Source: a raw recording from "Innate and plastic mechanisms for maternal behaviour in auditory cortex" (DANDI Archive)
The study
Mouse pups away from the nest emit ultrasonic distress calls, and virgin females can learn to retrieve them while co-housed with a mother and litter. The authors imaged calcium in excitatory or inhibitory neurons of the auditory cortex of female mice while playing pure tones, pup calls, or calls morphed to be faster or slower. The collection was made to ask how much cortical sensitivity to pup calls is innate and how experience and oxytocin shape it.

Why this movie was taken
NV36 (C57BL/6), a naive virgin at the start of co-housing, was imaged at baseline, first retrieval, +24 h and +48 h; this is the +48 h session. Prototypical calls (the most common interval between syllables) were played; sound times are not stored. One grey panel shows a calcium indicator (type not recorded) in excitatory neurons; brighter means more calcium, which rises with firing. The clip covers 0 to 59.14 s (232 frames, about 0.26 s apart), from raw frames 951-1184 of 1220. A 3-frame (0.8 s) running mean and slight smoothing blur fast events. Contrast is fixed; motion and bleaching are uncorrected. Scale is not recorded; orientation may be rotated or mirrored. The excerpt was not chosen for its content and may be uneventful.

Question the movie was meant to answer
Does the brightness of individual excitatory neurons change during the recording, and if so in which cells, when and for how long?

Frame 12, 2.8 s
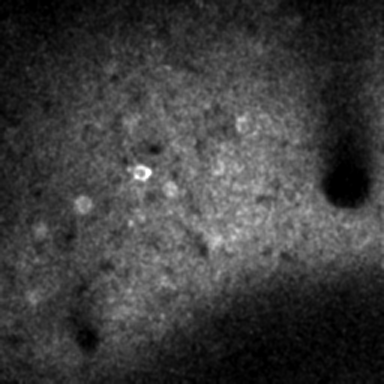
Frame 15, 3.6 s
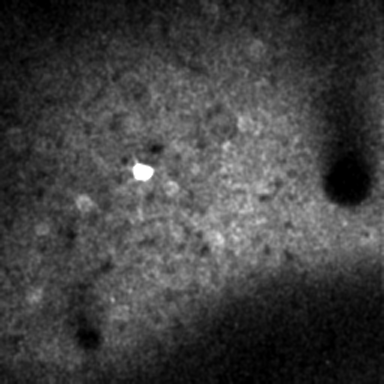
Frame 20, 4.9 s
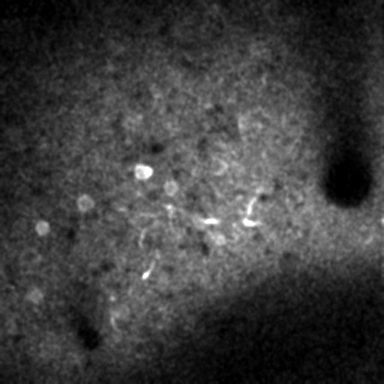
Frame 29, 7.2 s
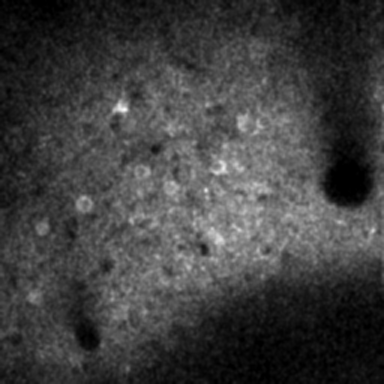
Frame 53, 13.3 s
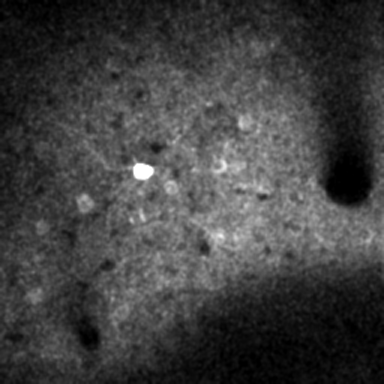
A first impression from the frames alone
One excitatory neuron bursts in an all-or-none way on what looks like a 10.2 s grid, with skipped slots. Seen in the frames: the same soma reaches the display ceiling four times, with onsets near 2.8, 13.1, 33.5 and 43.8 s. The gaps are 10.2, 20.5 and 10.2 s. Each episode stays clipped for about a second and recovers along a similar course, and no half-sized event appears between them. At the grid time near 23.6 s the soma stays silent although the neuropil swells. Inference: a regular stimulus that sometimes fails to fire this cell would explain it. So would a slow movement or state rhythm, or chance, since only three intervals are available. Clipping may hide differences in size, so the stereotypy concerns timing and duration only. The background gives no stimulus period.

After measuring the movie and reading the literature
One neuron fires near a ten-second beat
One nerve cell in a mouse's auditory cortex lit up strongly at four of six evenly spaced times about 10.2 seconds apart, perhaps because sounds were played on that schedule, but sound times are not stored and the mouse's own movements are not ruled out.

What cannot be tested comes first: sound times are not stored, most raw frames are unavailable, and the same cell was not found in other sessions. The cause is therefore open.

What is seen: one excitatory neuron (1 cell, 1 movie) gives large calcium events in 4 of 6 slots of a 39.96-frame (10.23 s) grid fitted to its own onsets, with errors under one frame. It fills as a ring and then lights its dendrites. In 2 of 2 empty slots it changes by +45 and +27 units, within noise, against 1750-2100 at hits. Clipping hides peak size and unclipped widths vary, so 'large or nothing' is shown and 'all-or-none' is not.

Could processing have made it? The 3-frame mean blurs onsets by about one frame and cannot create a 40-frame beat. Contrast clipping creates the equal peaks. The one-minute excerpt limits the count to four events, and regularity this good arises in 1.75% of random sets before counting the choice of cell. Uncorrected motion is under about 1 px and cannot make the events.

Is the beat external? Tissue more than 60 px away brightens on the cell's grid (p=0.001), and does so when any one slot is dropped (p at most 0.028). However, the hits alone give p=0.076, so the raw effect rests on the two empty slots. Image movement also rises at the slots (p=0.034) and explains 47% of neuropil variance. With motion removed the lock remains (p=0.002), now carried by the hits. Motion peaks overall do not follow the beat. Other cells' events do not lock (p=0.14), and 0 of 5 sister movies show a significant neuropil lock. That detector is weak: it found only 3 of 20 injected responses in those movies. A playback schedule remains my best guess at about 60%; movement or arousal has about 20% and chance about 18%.

Why two slots are empty is speculation. The yes-yes-no order fits a cycle of the three calls in the session label, but has a 20% chance probability given four hits in six. A 120-frame recurrence across 5 call movies (p=0.035) fails when NV39, the main movie or NV36 +24 h is left out. Earlier work found low selectivity among pup calls.

Nearest known work is sparse bursting auditory cortex neurons after sound training. Nothing firmly new is left. The source paper could not be opened. The remaining raw frames and the playback log would settle it.

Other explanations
1. Movement or arousal rhythm: about 20%, raised from 12%. For: movement near the slots (p=0.034), motion leading neuropil by about 4 frames (r=0.47) and explaining 47% of its variance. Against: motion peaks as a whole do not lock to 40 frames (Rayleigh Z 0.04), the neuropil lock survives motion removal, and onset jitter is under 1 frame. Sound-evoked movement would fit either account.
2. Chance alignment of spontaneous bursts: about 18%. For: only four events, the cell chosen for being striking, 1.75% before that choice, no population lock. Against: the distant neuropil lock.
3. Random failure to an identical sound versus choice between calls: not separable with 2 empty slots.
4. Artefact: under 2% for the soma events. Ring-then-dendrite filling, sub-pixel shifts and no repeated frames argue against it. The sameness of peak size is made by clipping.

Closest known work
Nearest opened: PMC7459331 (passages opened): sparse layer 2/3 auditory cortex neurons give large prolonged bursts to a trained sound. Same: one very strong cell among weak neighbours. Differs: training, recorded spikes, known sound times, reliable trials; here 2 of 6 slots are empty. Left as new: nothing firm; only one cell's possible skipping within a pup-call session.
PMC10703882 (passages opened): such cells emerge from quiescence over days; not testable here.
PMC5830453 (passages opened): neurons tagged by pup calls show low selectivity among pup calls, against the two-of-three-calls reading.
PMC8186908 (passages opened): all-or-none evoked population responses; here one cell.
PMC8387235 (passages opened): tetrode and fibre responses to pup calls during co-housing.
PMC2214813 (abstract from search only): sparse sound responses in awake auditory cortex.

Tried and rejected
A grid phase shared by all recordings: rejected. A population event lock at 40 frames in the main movie: not found, p=0.14, best period 26. Frame-pattern recurrence at lags 40 and 80: none. The lag-33 peak in a check came from my 61-frame filter and vanished without it. Matching the cell at +24 h: failed. Block-rise detector: best period not 40. My earlier statement that no movement marks the slots: withdrawn. My earlier argument that the big neuropil step at an empty slot favours an external clock: withdrawn, since movement precedes it at frame 86. Paired axon and neurite events at similar grid delays: dropped as evidence, picked after seeing them, and a soma in the same list has events off the pattern (+12, +12, +24). Raw length 1220 = 30 x 40 + 20: dropped as numerology; the tone file's 1450 does not fit.

